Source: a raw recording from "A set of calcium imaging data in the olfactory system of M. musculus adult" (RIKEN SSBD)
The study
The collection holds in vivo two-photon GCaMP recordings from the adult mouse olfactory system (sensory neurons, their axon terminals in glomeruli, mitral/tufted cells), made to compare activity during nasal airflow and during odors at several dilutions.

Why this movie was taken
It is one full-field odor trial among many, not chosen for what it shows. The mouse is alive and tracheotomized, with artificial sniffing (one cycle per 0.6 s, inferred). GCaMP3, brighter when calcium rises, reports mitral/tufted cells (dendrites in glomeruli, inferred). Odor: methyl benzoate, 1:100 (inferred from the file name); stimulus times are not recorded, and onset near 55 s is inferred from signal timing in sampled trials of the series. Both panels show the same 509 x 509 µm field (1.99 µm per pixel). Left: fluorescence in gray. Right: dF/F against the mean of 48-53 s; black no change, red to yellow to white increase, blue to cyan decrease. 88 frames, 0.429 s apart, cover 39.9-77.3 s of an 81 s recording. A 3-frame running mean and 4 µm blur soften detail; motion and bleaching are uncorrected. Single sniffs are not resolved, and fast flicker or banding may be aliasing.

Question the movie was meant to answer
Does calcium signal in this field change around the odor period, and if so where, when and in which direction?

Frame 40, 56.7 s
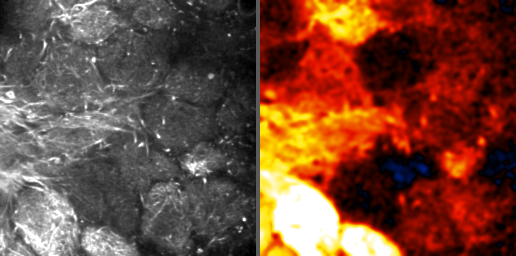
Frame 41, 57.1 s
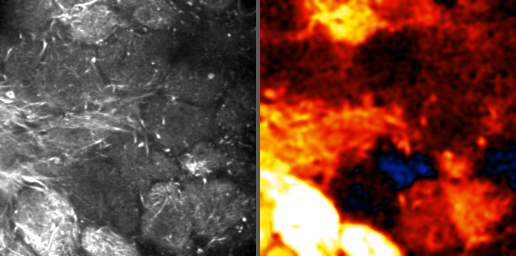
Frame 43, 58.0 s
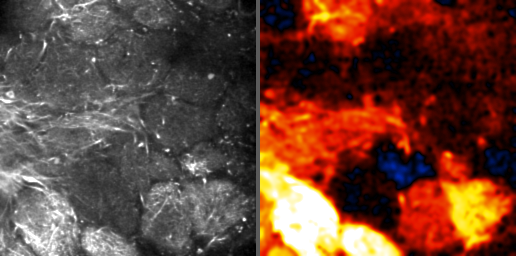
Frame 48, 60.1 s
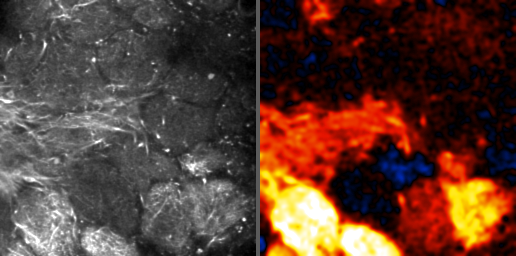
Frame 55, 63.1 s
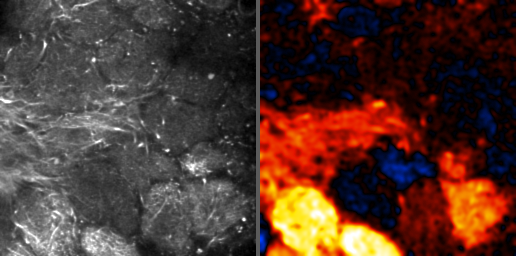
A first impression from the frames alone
One glomerulus is recruited late, outlasts the others, then drops into deep lasting suppression. The frames show this glomerulus near reference while the leading pair is already strong. It climbs from 56.7 s to a plateau, stays filled to its border at 70.4 s when the pair has collapsed, and is below reference from about 73 s to the end. A sharp border with the textured glomerulus persists while the two take opposite signs. Returning to baseline would need only odor clearance and GCaMP3 decay; going well below it implies loss of resting or airflow-driven activity. Slow odor build-up, delayed release from inhibition, sensory fatigue and recruited inhibition are inferred candidates. The earlier notes report the same sequence in two repeat trials. Raster-scan order cannot explain a lag of about three frames.

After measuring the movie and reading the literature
One odor module starts late, outlasts, then dims
In all three repeat odor trials of one imaged field, one glomerulus (a relay module for smell) became active about 1.3 seconds after the strongest glomerulus in view and stayed active about three seconds longer, then dimmed to about 28% below its starting brightness and stayed there to the end of the movie.

The missing tests first: there is no blank, other dilution, sensory-terminal recording or second animal, so cause and generality are untested. The count is one glomerulus, in 3 of 3 trials of one field.

A glomerulus is the knot where sensory axons carrying one odor receptor meet the dendrites of mitral and tufted cells, the bulb's output neurons. At 55.4 s the strongest glomerulus in view is already up about 50-90%, while the late one is near baseline. The late one reaches half its peak about 1.3 s after it, later than all eight other areas measured in each trial, though the textured neighbor comes within about 0.3 s in one trial. When the leading pair collapses at about 68 s, the late glomerulus is still well up, and at 70.4 s it is +40-56%. It crosses baseline at 72.6 s in every trial and stays at -27 to -29% to the end. A plain ellipse and all four quadrants agree.

The ordinary artefacts fail. Local shift is at most 0.15 pixel, and texture contrast inside the glomerulus does not fall. Against that, its texture correlation drops more than its neighbors'. The three-frame mean affects all areas alike, and the reference window matches earlier baseline. A slowed, delayed copy of the leading signal reproduces most of the hump (92-94% of variance) but not the undershoot.

The first reading needs trimming. There is no plateau: the response sags during odor. The undershoot is not unique: a top-edge glomerulus and the left edge also fall about 20% or more. The neighbor's opposite sign is weak in one trial, and recovery is unseen.

Dimming below start suggests loss of resting activity, which exists in awake mice and is suppressed by anesthesia (PMC13116878); it was not measured here. Undershoot does not track response strength, so exhaustion in proportion to response is unlikely. Slow sensory drive followed by after-suppression of the same input is favored, because slow and outlasting input signals, and calcium suppression matched by reduced glutamate, are documented (PMC8059884). Bulbar inhibition remains a serious rival.

The nearest work I opened, PMC4219419, already shows slow, late mitral responses during long odors. What may be left is the combination in one whole glomerulus; the likely source paper and a probable close relative (PMC3761593) could not be read. It is a clean new example of a known kind of timing diversity.

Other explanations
1. Bulbar circuit: release from inhibition, then recruited inhibition. For: a small bump when the leading pair collapses, an off-burst then undershoot in a top-edge glomerulus, and suppressed regions during odor. Against: the early dip is clear in one of three trials, and the undershoot deepens after the strongest glomeruli are quiet. Needs inhibition blocked; not runnable. About 30%.

2. A slowly formed product, impurity, or absorbed odor. For: lag at both ends. Against: it does not by itself give the undershoot; no chemistry. About 10%; can combine with the favored account.

3. Airflow or sniff change after odor lowering resting drive in some glomeruli. Flow record absent, so untested. About 7%.

4. GCaMP3 kinetics or shared bleaching. Against: flat pre-odor trace, small drift in a non-responding area (-0.02 to -0.05), and the failed low-pass undershoot. About 4%.

5. Focus or motion. For: lower texture correlation in this glomerulus. Against: texture contrast kept, local shift 0.15 px or less, and a sharp border with a stable neighbor. About 4%.

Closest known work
Nearest opened: PMC4219419 (passages). Single-cell GCaMP3 imaging in anesthetized mouse bulb with 15 s odors: most mitral responses peaked later than 3 s, some rose and decayed slowly, and mitral cells occasionally showed off-responses, whereas tufted cells were fast. Same: slow, diverse timing during a long odor. Differs: cell bodies rather than whole glomeruli, other odors, and no late-then-below-baseline sequence in the passages read. Left as possibly new: late onset, outlasting and a flat undershoot together in one whole glomerulus.

PMC8059884 (passages): glutamate input to mitral/tufted dendrites shows slow rises and prolonged returns after odor offset, differing between glomeruli, and nearly all calcium suppression is matched by reduced glutamate. Differs: 2-4 s odors, and no such sequence in the passages read.

PMC11908152 (passages): excitation and suppression in mitral/tufted glomeruli across concentrations. Differs: response size during odor, not the post-odor course.

PMC13116878 (passages): resting glomerular activity in awake mice is partly airflow-driven and reduced by blocking sodium channels, and is suppressed under anesthesia. Differs: no such odor sequence in the passages read.

PMC3610170 (passages): apparent off responses can follow sniff bursts in awake mice. Differs: sniffing is inferred to be artificial here.

PMC3761593 (attempted, not in the open collection): the title names a post-odor afterimage, so it may be the nearest relative, but it is unread.

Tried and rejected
Rejected: drift, shared bleaching and saturation, and a first-order low-passed copy of the leading signal as a full account. Rejected: undershoot proportional to excitation across the field. Not established: an inhibitory dip before the rise. Not used: the pixel correlation of peak with undershoot inside the glomerulus (0.68-0.73), because both scale with labeling brightness. No absolute firing level was inferred, because the detector offset is unknown and not subtracted. Two final literature searches failed because the search limit was reached.

Processing: the 3-frame running mean blurs onset by about one frame but acts on all areas alike, so it cannot make a three-frame lag or a lasting undershoot. The 48-53 s reference is not chosen from a high: 43-48 s averages within 0.02 of it. The 4 um blur does not cross the glomerulus. The excerpt ends at 77.3 s, so recovery is unseen, and 0-39.9 s was not seen. This is a single optical plane, so parts of the glomerulus above and below are unmeasured.

